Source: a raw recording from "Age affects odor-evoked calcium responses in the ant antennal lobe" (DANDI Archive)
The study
The authors image odour-evoked calcium signals in the antennal lobe of living clonal raider ants (Ooceraea biroi) and ask whether odour coding differs between young, nurse-like ants (about two weeks old) and older, forager-like ants (about two months old). Ants received five general odorants, two alarm pheromones or paraffin oil solvent; odours were at 3% or 48%.

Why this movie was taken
It is one of many recordings in that collection, not selected for what it shows. A 15-day-old worker received 3% 3-hexanone, a general odorant, triggered from 2.4 to 7.4 s. GCaMP6s (brighter when calcium rises) is in Orco-positive olfactory sensory neurons, whose axons end in the glomeruli. Right antennal lobe; up is lateral, right is anterior, though the picture may be rotated or mirrored. Two-photon volumes are 1.21 s apart, 40 frames, 0 to 47.18 s; 0.385 µm per pixel. Top row: mean of four planes 25-70 µm deep; bottom: four planes 85-130 µm deep; other glomeruli are missed. Left: fluorescence, contrast set separately for each row. Right: change from the mean of the first three volumes (dark grey none, brighter a rise, black a fall). Planes were aligned in x and y only; depth shifts can cause flicker or mottling, and bleaching slow dimming.

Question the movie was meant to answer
Does calcium in the antennal lobe change around the odour stimulus, and if so where, when and for how long?

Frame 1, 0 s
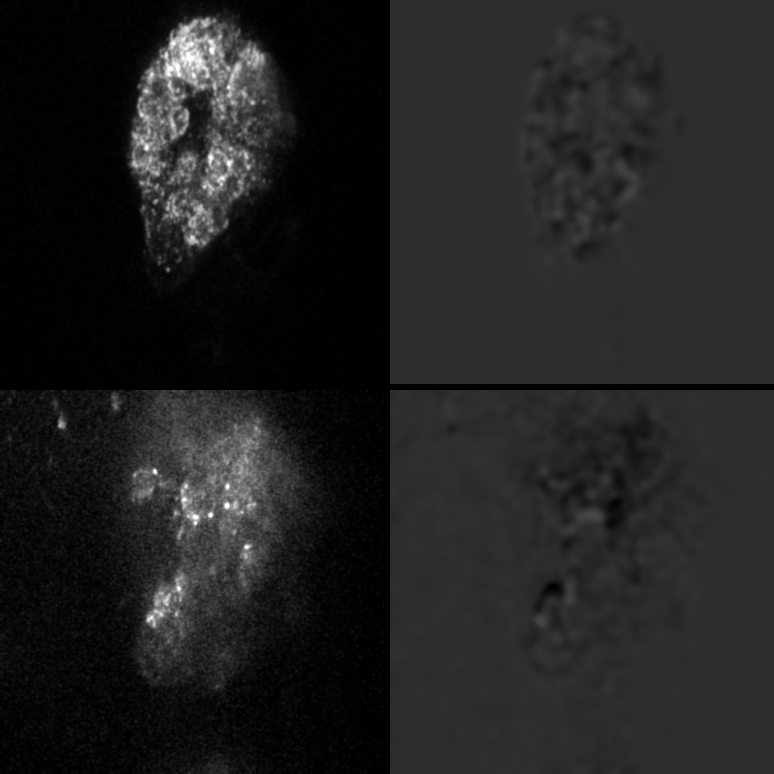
The antennal lobe is at rest here, before the odour. Olfactory sensory neurons in the antenna send axons to its glomeruli, where they synapse onto projection neurons and local interneurons that carry no label in this ant. In insects generally, neurons sharing an odorant receptor converge on one or a few glomeruli, so an odour becomes a spatial pattern of input. The receptor pairs with Orco to form an odour-gated cation channel; spikes then open calcium channels in the axon terminals, and GCaMP6s reports that calcium.

In the shallower planes, sensory terminals pack the lobe into rounded, grainy glomeruli around a dark core, probably neuropil or tract where few labelled axons end. Deeper, several glomeruli appear as partial rings of puncta, suggesting that terminals concentrate at their rims. Brightness here combines resting calcium with sensor amount and terminal density, so a bright glomerulus is not necessarily an active one.

The change maps show fine mottling and, in the deep planes, neighbouring rises and falls along glomerular edges, better explained by slight tissue movement than by firing. No glomerulus shows a convincing whole-unit rise. The test is whether 3-hexanone recruits a few glomeruli, many, or none among those sampled.

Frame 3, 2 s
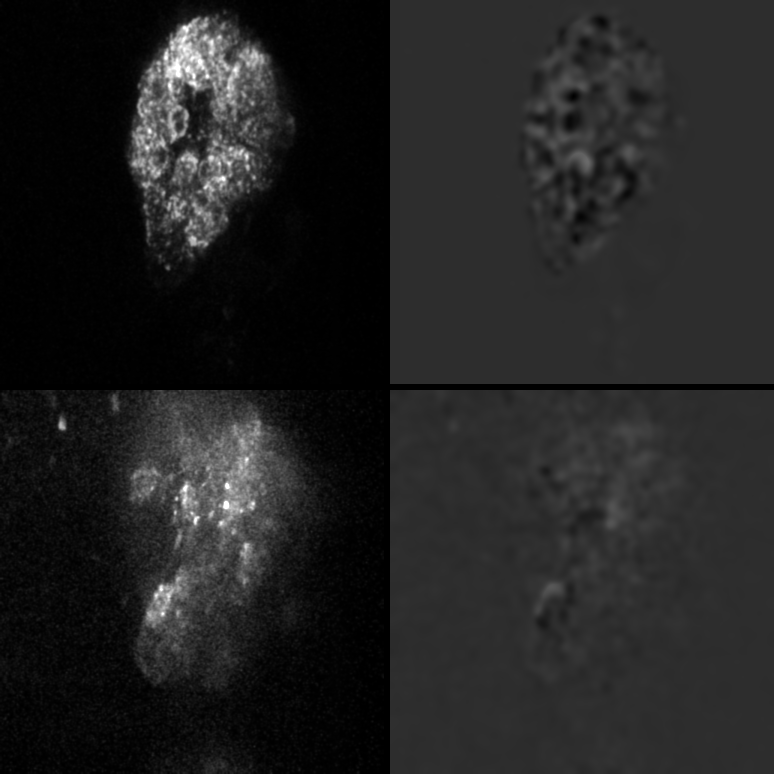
The sensory terminals are still essentially at rest: no glomerulus brightens as a whole. This volume falls right at the odour trigger, so 3-hexanone has probably had little or no time to reach the antenna, open Orco-containing channels and send spikes to the lobe.

What changes is which slice of each glomerulus is sampled. Beside the core, one glomerulus now shows a clearer terminal-rich rim around a dark centre, while a ringed one on the far side of the core loses its outline, and the deep circle of puncta looks less complete. The brain has probably shifted slightly in depth, perhaps through muscle or haemolymph movement in the living ant.

The deep rim that was low at 0 s is now high, with a fall just inside it. Such paired changes fit displacement better than calcium entry, and some reversal is built in because all three volumes so far form the baseline. A real response should fill a glomerulus and persist.

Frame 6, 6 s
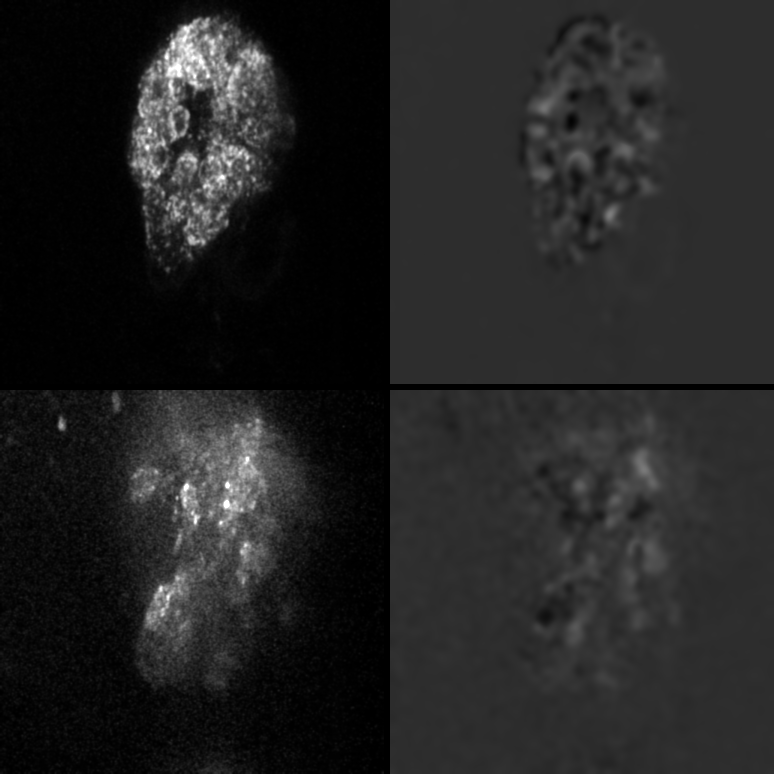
The sensory terminals of a few deep glomeruli are probably beginning to answer 3-hexanone, about 3.6 s after the valve opened. They stay near baseline through 5 s. Then, in the latest volume, the elongated glomerulus on one side of the lobe rises by about 20%, with smaller rises of about 13% in a rounded patch nearby and in one spot of the large glomerular group opposite. Odour travel to the antenna probably accounts for much of the delay, since receptor channels and spikes act far faster than one volume. In the shallow lobe, a compact patch just outside the ringed glomerulus brightens by about a quarter at the same moment.

Tissue displacement is mixed in. Part of the shallow lobe's outer margin darkens, with brightening just inside it, and falls appear within the large deep group. Yet the surrounding deep tissue has hardly changed since 5 s, and the shallow shift is no larger than at 2 s, when the elongated glomerulus was only about 5% up. Displacement alone therefore explains these rises poorly.

The ant may have moved in reaction to the odour or air flow, or spontaneously. Rises that fill each glomerulus, outlast this shift and then decay would confirm calcium entry.

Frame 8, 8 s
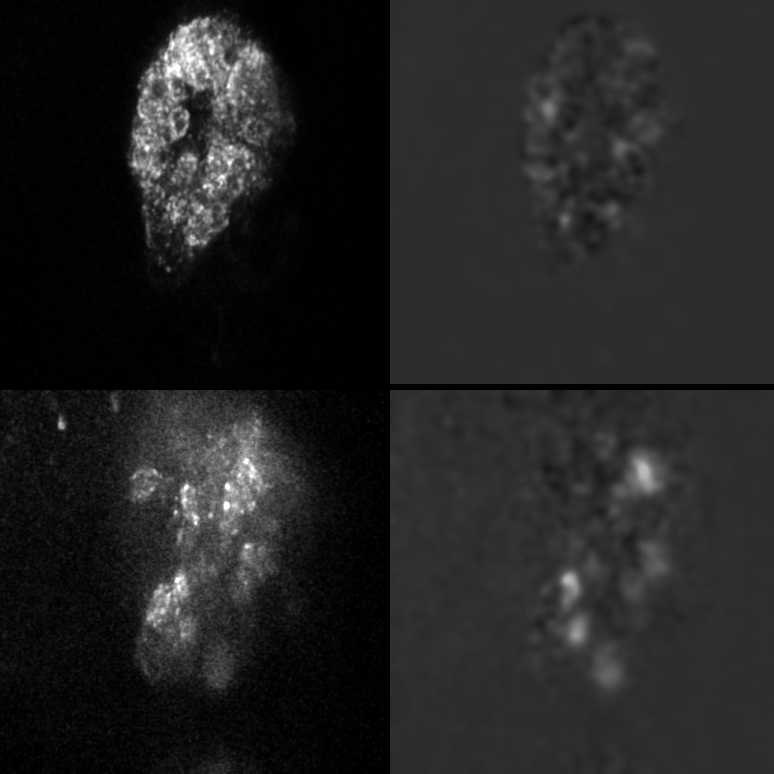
Several deep glomeruli now answer 3-hexanone. Two volumes of growing signal take shape as separate compact rises: a strong one in the elongated glomerulus, up by nearly 40%, two of similar size within the large glomerular group across the lobe, and a fainter one of about 20% filling a rounded glomerulus at the end of the lobe farthest from the elongated one, which also brightens in raw fluorescence. The nearby rounded patch stays weakly raised.

The falls beside these rises have largely faded, and the shallow margin's dark rim has gone, so the displacement seen at 6 s is easing while the rises strengthen. That favours calcium entering the terminals of selected sensory neurons. Most shallow glomeruli show only mottling, but the compact patch outside the ringed glomerulus stays nearly 30% up as the mottling eases, so one shallow site may respond too.

The signal is still strong just after the valve closes at 7.4 s. Odour travel time and lingering, plus GCaMP6s's slow kinetics, could explain that lag. Some shallow outlines have still changed, so a depth shift could contribute; decay with stable outlines would strengthen the case.

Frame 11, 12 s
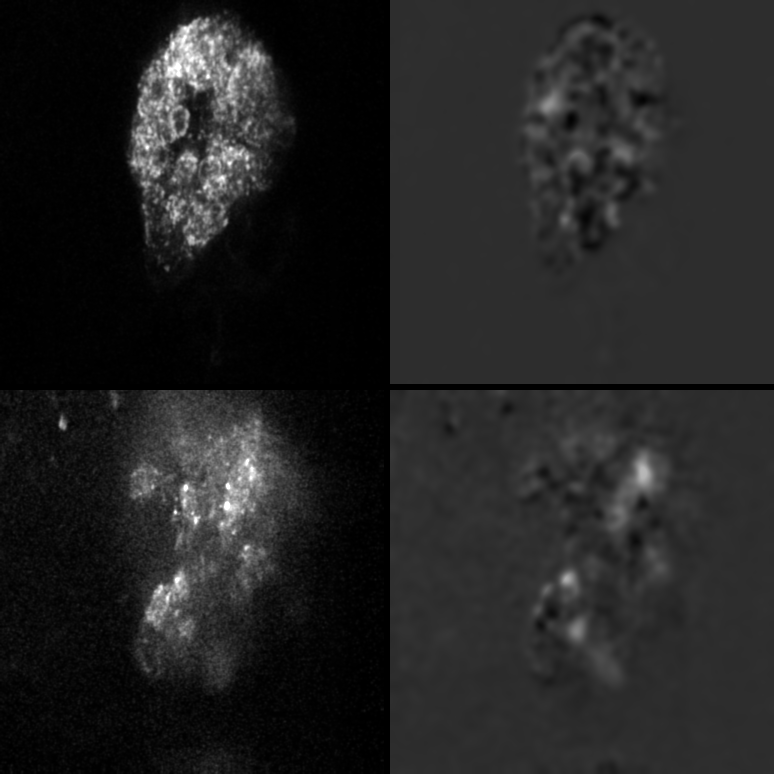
The selected deep glomeruli keep their raised calcium almost 5 s after the valve closes, but most are already declining. Calcium peaked at about 8 to 10 s; by 12 s the two foci in the large group have slipped from around 45% to 36% and 29%, while the elongated glomerulus, still with the highest peak, falls only from about 40% to 33%. The patch on the elongated glomerulus's side becomes faint. GCaMP6s decays over a second or so in many neurons, so sensor lag alone probably does not explain this. In fruit flies, too, some receptor-neuron axons keep raised calcium after an odour ends (PMC5960692). Residual 3-hexanone, continued receptor firing or slow calcium clearance could contribute, and these frames cannot separate them.

The tissue shifts back and forth meanwhile: shallow mottling strengthens, eases, then returns, and the ringed deep glomerulus now looks filled in. A streak extends from the elongated glomerulus at 12 s with the last of these swings, so it is probably displacement. The main rises survive them, which strengthens the case for calcium. The rounded glomerulus is less secure, because it dims, partly recovers and dims again alongside the movement. The compact shallow patch outside the ringed glomerulus varies between about 28% and 40% but never disappears, even when the mottling is weakest, so a local shallow response is plausible.

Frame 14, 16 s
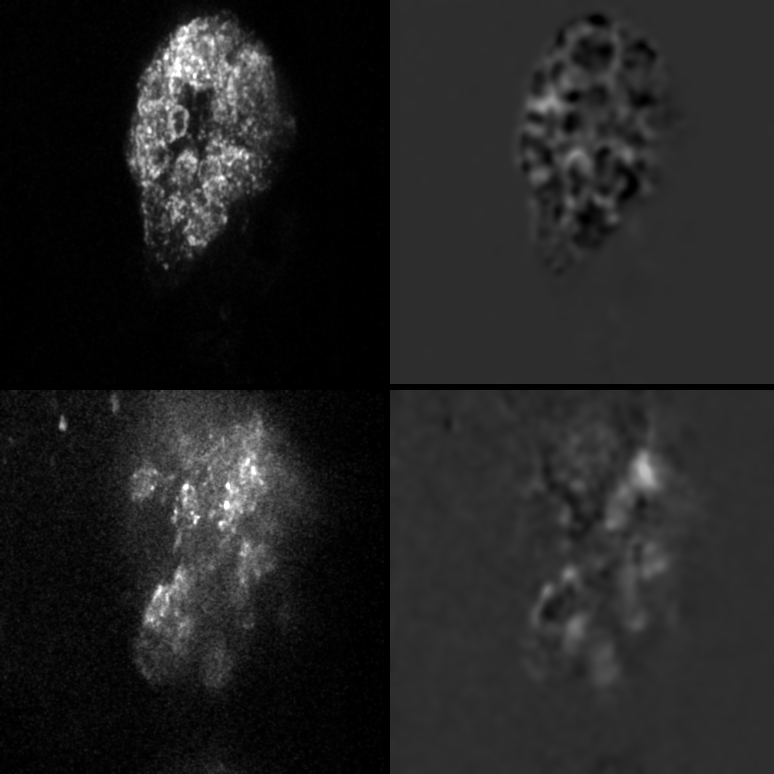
The deep response is now splitting: the two foci in the large glomerular group keep fading, to about half their peak by 16 s, while the elongated glomerulus stays high more than 8 s after the valve closed. At 13 s the shallow mottling is at its weakest for this interval, and all three rises are still there. That supports calcium in the sensory terminals, perhaps with slower clearance or longer receptor firing in some neuron types.

The brain then shifted again, probably in depth. By 16 s many shallow glomeruli show raised rims around darker interiors and sharper raw outlines, and the large deep group gains a similar bright edge around a fall. Presynaptic inhibition could lower calcium inside glomeruli, but would not redraw their borders.

The elongated glomerulus rebrightens, the patch on its side revives and the streak first seen at 12 s strengthens again during this shift, so I would not count these as renewed firing. The rounded glomerulus stays faintly raised, at about half its 8 s value, but also looks more sharply outlined, so it remains uncertain.

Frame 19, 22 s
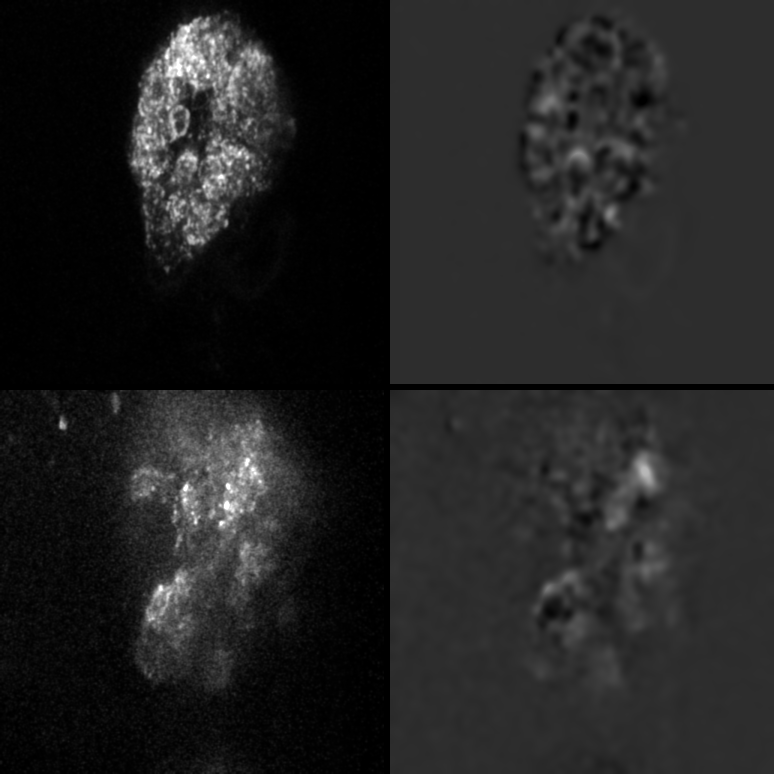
The deep glomeruli now differ in how fast they return to rest. In the large group, what remains of the two foci is mostly a bright margin around a deepening dark interior, and the rounded glomerulus holds a faint rise of under 10%, less than half its 8 s value. The elongated glomerulus is still clearly raised more than 14 s after the valve closed, but slips from about 39% to 32%.

The brain seems to have settled near a new depth: the shallow rims and dark interiors largely hold their pattern from 17 to 21 s, then soften a little. Over these steady volumes the tissue around the elongated glomerulus does not dim, so its gradual fall fits calcium being cleared from terminals as firing wanes. The large group's dark interior is better explained by displacement than by inhibition, since its rim stays high alongside it.

The size of the elongated glomerulus's rise remains uncertain. Lingering odour or prolonged receptor firing could sustain its calcium, but a lasting depth offset could also hold brighter terminals in view and add to it. The neighbouring patch and streak keep steady, weak rises that follow this offset and remain uncertain.

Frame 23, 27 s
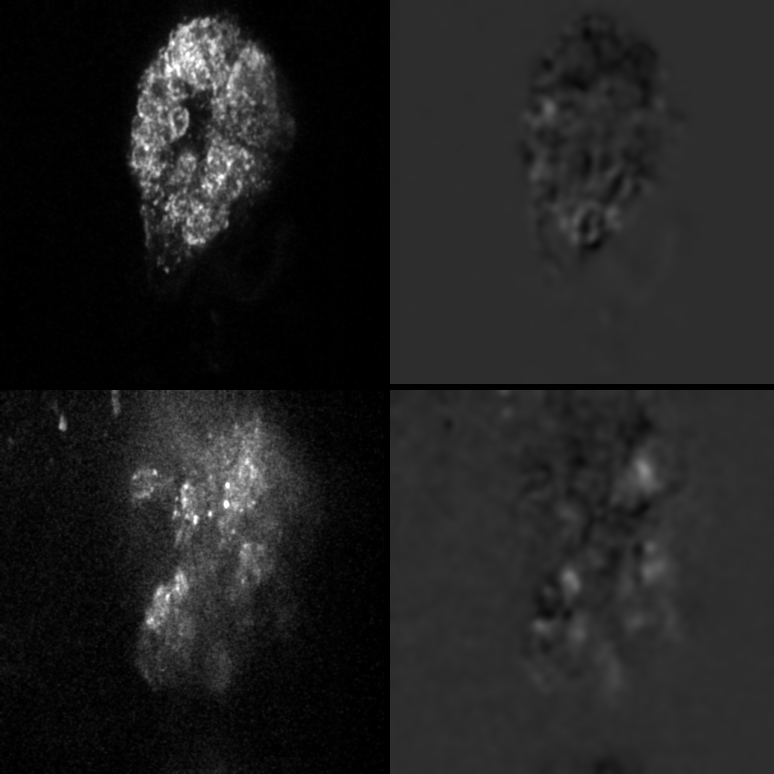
The elongated deep glomerulus still holds raised calcium about 19 s after the valve closed, though less than before, and this interval gives a better test of that. From 22 to 25 s the brain stayed at its offset depth, with shallow rims and the large group's dark interior barely changing, while the elongated glomerulus dropped by about a quarter, from 32% to 24%. Then, within one volume, the tissue moved back closer to its baseline position: the shallow pattern collapsed to faint mottling and the large group's dark interior shrank.

The streak beside the elongated glomerulus, which stood out more clearly by 25 s, vanished with that move, so it was probably displacement. The elongated rise survived at about 17%. A fall at fixed depth followed by survival of the move makes depth offset an incomplete explanation; slow clearance or continuing receptor firing fits. Alignment is still imperfect, however: deep rims look sharper and falls flank the rise. The small foci in the large group and the patch across from it are therefore uncertain, not new firing. The shallow patch outside the ringed glomerulus more than halves with the move, so part of its long rise was also offset. The overall darkening comes in that same volume, too abruptly for bleaching, and is probably displacement.

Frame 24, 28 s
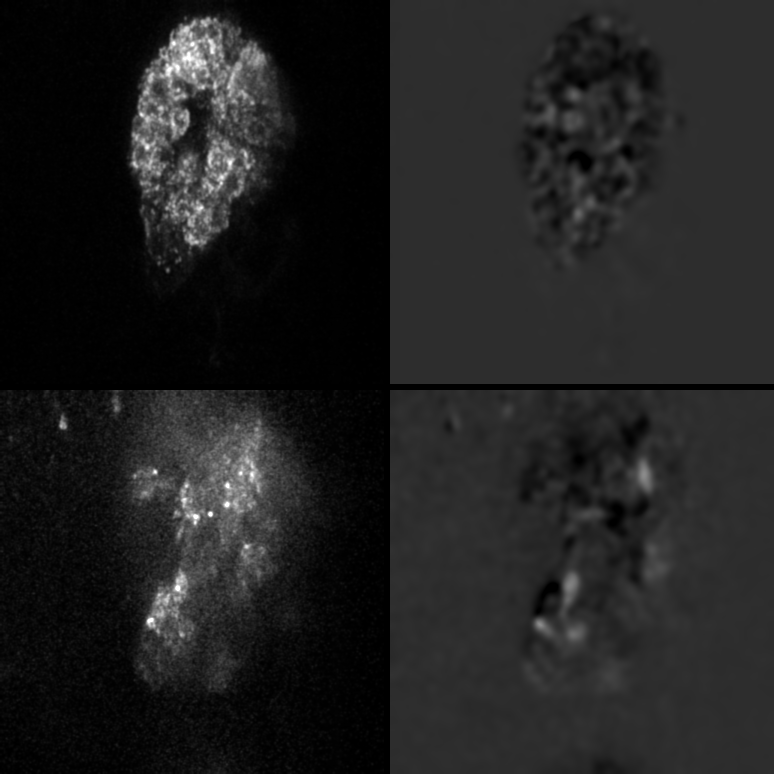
The brain has shifted again, probably in depth, so the deep sensory terminals are being sampled through a different slice, and nothing here requires new firing. The shift is opposite to the offset held from 16 to 25 s and resembles the sampling of the first volumes. In one 1.2 s volume, shallow mottling returns throughout the lobe and the ringed glomerulus beside the core loses its clear outline. In the deep planes the small ringed glomerulus breaks into scattered puncta. The large group regains a dark crescent flanked by sharp bright foci, and a short streak appears beside a strong fall between the groups. Such paired edges fit displacement better than calcium entry or inhibition.

The elongated glomerulus shrinks from a broad rise to a narrow strip along its outer edge, and the patch on its side fades slightly. The strip is as bright as at 27 s, while its flanks fall along with the surrounding deep tissue, so the abrupt change of shape is probably mostly movement. The glomerulus is still roughly 10% above the most similarly sampled baseline volume. Some residual calcium is therefore likely, but its size cannot be judged closely from this volume.

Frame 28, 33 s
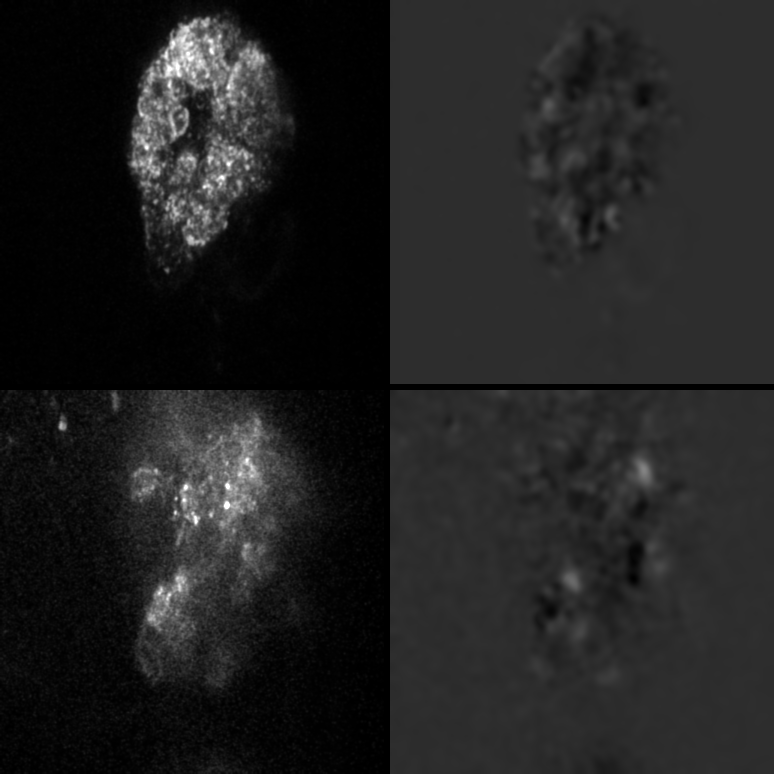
The brain held its offset depth from 28 to 31 s, then moved back towards its baseline position within one volume, giving a second look at what calcium signal remains. The shallow mottling collapses, the ringed glomerulus beside the core and the small deep one regain their outlines, and the streak between the deep groups vanishes with its neighbouring fall. Those changes were therefore sampling effects, not firing or inhibition.

The elongated glomerulus stays raised as a compact patch about 25 s after the valve closed. Surviving a second return makes residual calcium in its sensory terminals plausible, through slow clearance or lingering receptor activity, but an imperfect return could also leave it bright. In the large group, the sharp edge focus disappears, while one compact focus persists and another is only faint. The fall beside them, and a narrow dark band against the patch on the elongated glomerulus's side, show that alignment is still incomplete. The rounded glomerulus is nearly at baseline, consistent with recovery. No new response appears.

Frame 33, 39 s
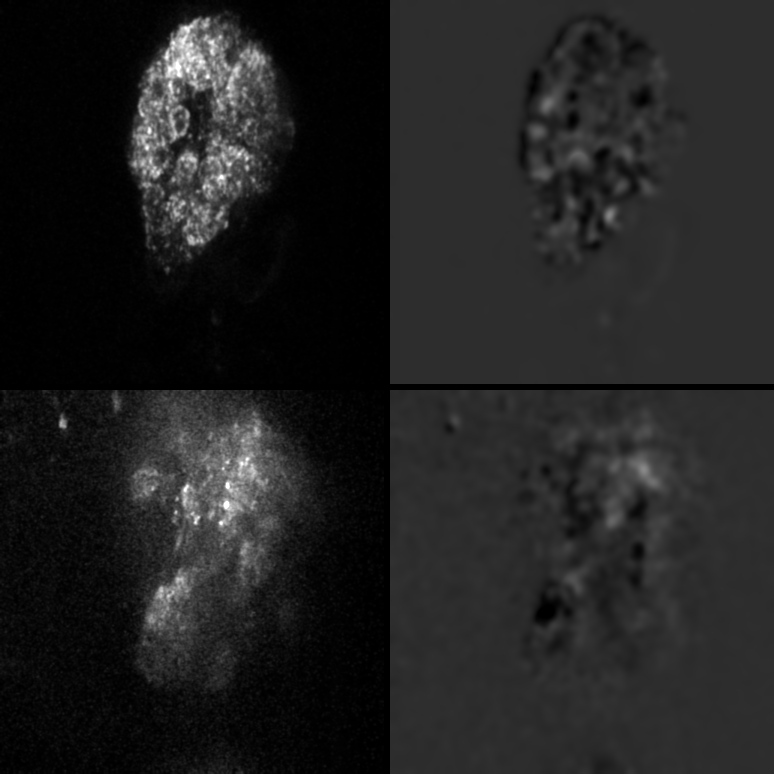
The brain has moved off its baseline position again, and no sensory terminals show a convincing new response about 31 s after 3-hexanone's valve closed. Shallow mottling returns by 34 s and then persists with small swings, joined by a dark outer margin with brightening just inside it, much as at 6 s. The ringed glomerulus beside the core keeps its outline this time, so the tissue has probably taken a different offset from that at 28 s.

The elongated deep glomerulus stays raised, but its rise broadens from about 13% to 20%, and by 35 s a second patch appears beside it where the streak stood until 25 s. A feature that comes and goes with tissue position is better explained by displacement than by renewed firing, and the broadening makes the residual calcium I favoured at 33 s less secure.

The compact focus in the large group fades sharply between 34 and 35 s as the neighbouring fall deepens, so this is not clean calcium clearance or proof of inhibition. The rounded glomerulus remains near baseline, consistent with recovery.

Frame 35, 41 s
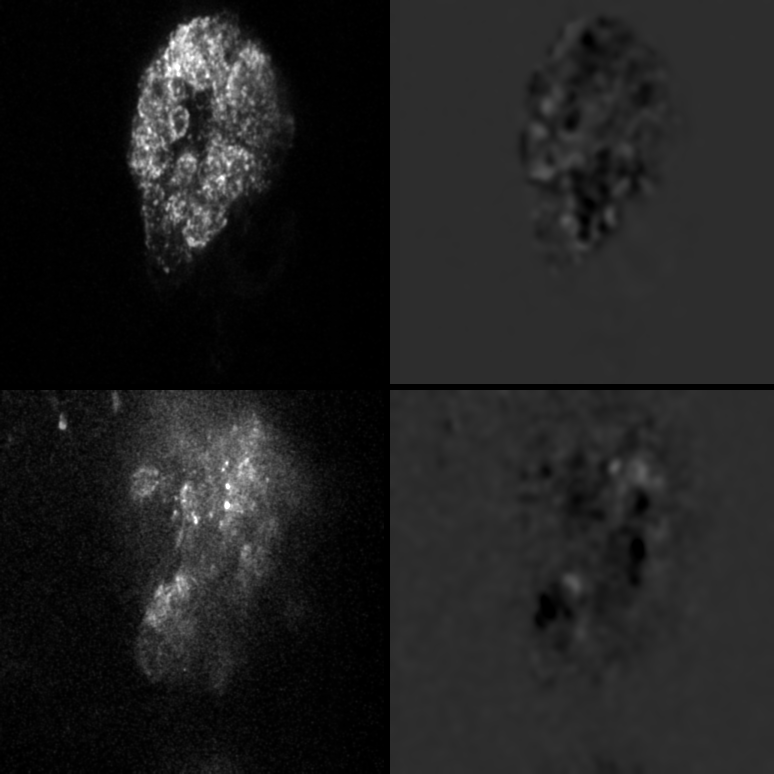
The sensory terminals of the elongated deep glomerulus lose most of their remaining rise, about 34 s after the valve closed, but calcium clearance probably explains only part of that. The second patch beside it vanishes within one volume, by 40 s, while the main rise narrows to a strip and then dims to a weak patch by 41 s. After roughly half a minute of slow change, so abrupt a loss fits a new slice through the tissue better. That supports displacement over renewed firing for the broadening seen around 35 s.

The brain is moving but has not returned cleanly to baseline. Shallow mottling swells at 40 s and then eases, with the dark outer margin, yet patchy falls remain at the lobe's narrow end. The deep falls beside the elongated glomerulus deepen, and a small rise still borders the large group's dark interior. Such pairs are not evidence of inhibition. No new response appears.

